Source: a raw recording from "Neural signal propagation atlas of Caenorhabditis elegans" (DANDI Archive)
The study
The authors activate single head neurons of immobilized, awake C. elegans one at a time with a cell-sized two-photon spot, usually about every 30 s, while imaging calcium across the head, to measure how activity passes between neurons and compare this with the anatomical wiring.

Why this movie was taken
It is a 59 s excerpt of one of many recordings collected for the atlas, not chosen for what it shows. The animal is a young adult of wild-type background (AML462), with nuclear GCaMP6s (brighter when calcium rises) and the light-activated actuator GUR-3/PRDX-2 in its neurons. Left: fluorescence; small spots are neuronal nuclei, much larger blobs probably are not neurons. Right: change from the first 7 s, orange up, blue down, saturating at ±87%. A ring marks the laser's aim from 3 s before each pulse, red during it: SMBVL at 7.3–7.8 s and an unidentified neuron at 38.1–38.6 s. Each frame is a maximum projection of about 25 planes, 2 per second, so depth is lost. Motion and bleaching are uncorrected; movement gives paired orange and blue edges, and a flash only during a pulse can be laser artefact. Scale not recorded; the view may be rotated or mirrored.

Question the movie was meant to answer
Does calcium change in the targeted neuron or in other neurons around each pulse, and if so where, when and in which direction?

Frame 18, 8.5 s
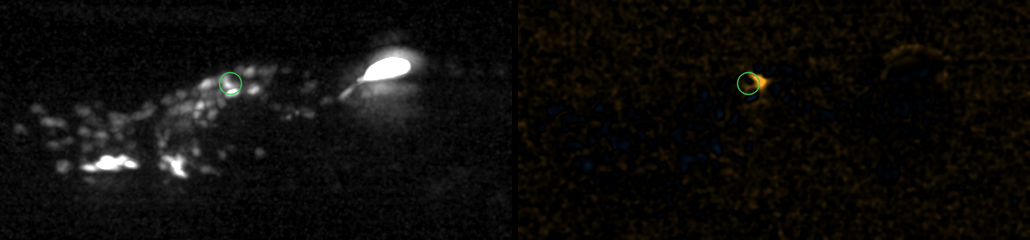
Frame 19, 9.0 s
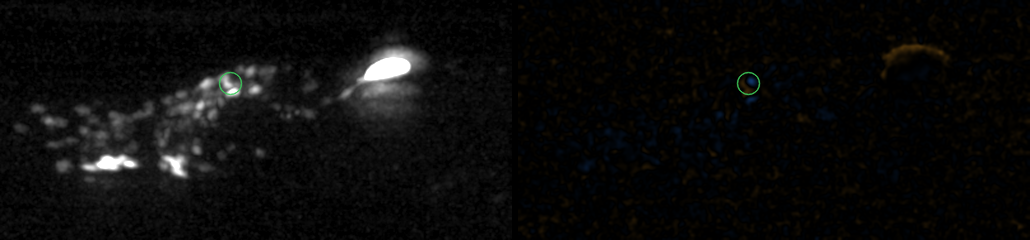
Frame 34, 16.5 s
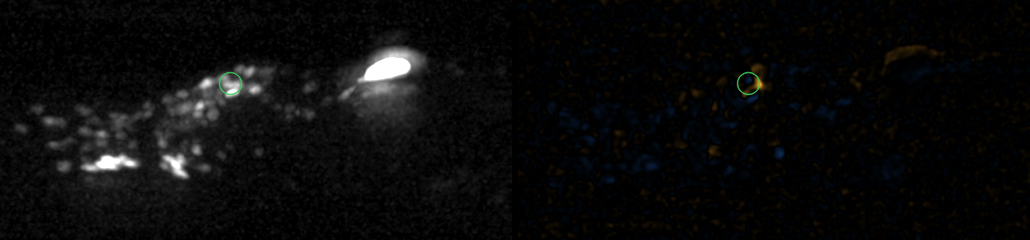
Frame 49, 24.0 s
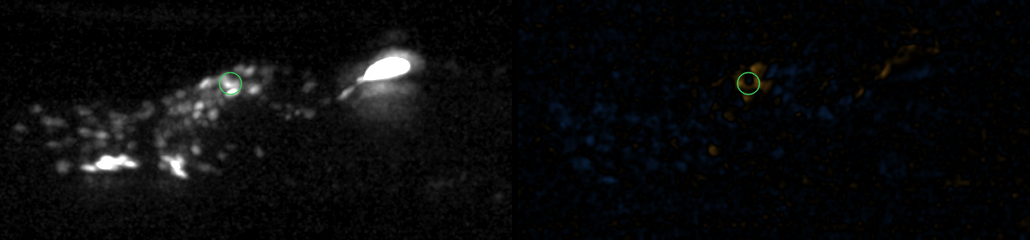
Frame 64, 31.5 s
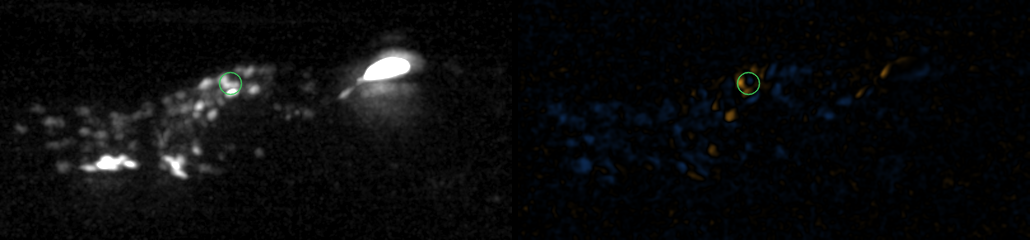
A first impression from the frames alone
At both aims the nucleus that dims after the pulse is offset from the signal that later rises. After each pulse a nucleus-sized loss appears within about a second. At SMBVL's aim the later gains wrap around that loss, and at the second aim the gain starts at 42-43.5 s on the side toward the bright lower cells, with the loss still visible beside it. The hit nucleus and the responding nucleus may therefore be different cells. One possibility is that the beam bleaches the cell it hits while neighbours are excited; another is that one nucleus rises out of focus or shifts slightly. PRDX-2 is proposed to relay hydrogen peroxide to GUR-3, so light-generated oxidant reaching adjacent actuator-bearing cells is a speculative third. This matters because the neuron called 'stimulated' may not be the one driving downstream cells.

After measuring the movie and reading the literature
Laser dims a spot; brightening peaks beside it
Both laser pulses in this worm abruptly dimmed a small spot at the aim, probably by bleaching, and the brightening that followed peaked slightly to one side, but a flattened movie cannot say whether one cell or two are involved.

The question is whether the cell hit by the laser and the cell that later brightens are the same. The decisive test, segmentation in the raw planes, could not be run, and the projected substitute partly favours one cell.

What is seen: in 2 of 2 pulses a small spot at the aim dims abruptly. SMBVL's spot loses about 45% by the first clean frame and the second aim's spot about half. With one statistic applied everywhere, 0 of 55 and 0 of 48 other nuclei fell as far in proportion, though in counts 3 of 48 matched the second. Averaged over the whole aim disc the falls are only 15% and 25%, the first unremarkable. The dark spots are narrower than a nucleus. Bleaching is the likely cause (inference); the source paper bleached tagRFP-T in targeted neurons with the same laser.

The later gain is displaced. At the second aim it starts 3.5 s after the pulse, and its centre lies 5.6 displayed pixels from the loss. No pulse-free window gave a comparable gain there. At the first aim gains appear right and left with different timing, but drift and a flickering nucleus can produce false rim gains, so the wrap-around is weaker evidence.

Two overlapping nuclei would explain this, since nuclear GCaMP should mix and not leave a lasting hole. Against that, the second gain is only 3.9 pixels from the nucleus's own pre-pulse centre. Shifting the pre-pulse image by about two raw pixels reproduces the later one at a correlation of 0.95. Both dimmed spots rise again, the first transiently from 0.54 to 0.82 of baseline and back to 0.61, as one bleached but responding nucleus would, or as overlap from neighbours would. I give two cells about 45% and one cell about 40%.

The maximum projection could itself create the appearance: a bleached nucleus lying over another at a different depth gives a dark centre with a bright rim, and depth smoothing adds to this. Frame averaging affects only the right panel. The 59 s excerpt limits what is known about recovery.

Elsewhere the pair did not clearly repeat in 8 evaluable pulses from five movies. One pulse dims and refills in place. Five brighten within about two raw pixels of the aim without clear loss. So the claim is confined to two pulses in one worm.

Whether the responding cell was hit directly, driven through synapses or reached by peroxide, and which cell drives others, is untested. Off-target two-photon activation is known in mouse, and the source paper says most close neighbours stay silent. This is a modest targeting caution, worth checking in raw planes.

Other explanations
1) One nucleus, bleached then responding (about 40%). For: dimmed spots rise again and aim 1's does so transiently; offset below a nuclear diameter; shifted pre-pulse image fits at 0.95; in rec_16073368 the dimmed spot itself refills past baseline. Against: a lasting hole beside a bright rim is not expected of mixing nuclear protein; five aim-centred responders elsewhere show offsets of only 0.3-2.1 raw px.
2) Local shift or focus change (10-15% as main cause). For: shift test at aim 2; drift to 1.6 px and a flickering nucleus at aim 1. Against: near aim 2 neighbours moved at most about 0.7 displayed px; light inside the aim-2 ring more than doubles.
3) Calcium inhibition instead of bleaching (about 10%). For: partial recovery. Against: complete within a frame or two and aim-centred in 3 of 3.
4) Laser flash or frame averaging: rejected for the left-panel values; the flash is over by frames 18 and 79-80 and the losses follow it.
5) Peroxide spread to adjacent GUR-3 cells (under 5%): nothing here tests it.
6) Nuclear GCaMP leaking after damage (a few per cent): not tested; at aim 2 gain far exceeds loss.

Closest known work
Nearest: PMC10632145 (opened in passages; source paper). Same: same laser and animals, selective bleaching of the targeted neuron, check on close neighbours. Different: bleaching shown for tagRFP-T; neighbours mostly silent. What is left as new is only that GCaMP itself can carry a bleach mark at the aim (3 of 10 evaluable pulses) and that in 2 of those the later gain is displaced.
PMC11228852 (opened in passages; TWISP): says soma illumination of GUR-3/PRDX-2 helps confine light to one neuron; no bleach/response mismatch found there.
PMC13014349 (opened in passages): off-target two-photon activation of closely packed neurons in mouse; no bleach mark of the hit cell seen in the passages read.
PMC10846536 (opened in passages): spatial precision of two-photon stimulation in mouse.
PMC9521893 (opened in passages): proposes that H2O2 crosses the membrane and acts through PRDX-2 with GUR-3 or LITE-1; not spread between neurons.
PMC4408612: could not be opened.

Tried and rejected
My first nucleus control compared the lowest pixel at the aim with peak values at other nuclei; this was unfair and is replaced by the like-for-like control of a check. Local registration at aim 1 is biased by the changes themselves, so nucleus centroids were used. Unshifted pattern correlation does not separate one cell from two: it also drops at aim-centred responders (ADLR 0.87, ADER 0.85), where shifting does not help. Thresholded gain centroids gave smaller offsets of 2.7-2.9 raw px in the main movie, which also speak against a wide separation. The Gaussian fit of a check runs toward the ring edge at aim 1, RMDVR and both rec_16073368 pulses and is not used there. AQR's ring patch is too thinly covered for the shift test.

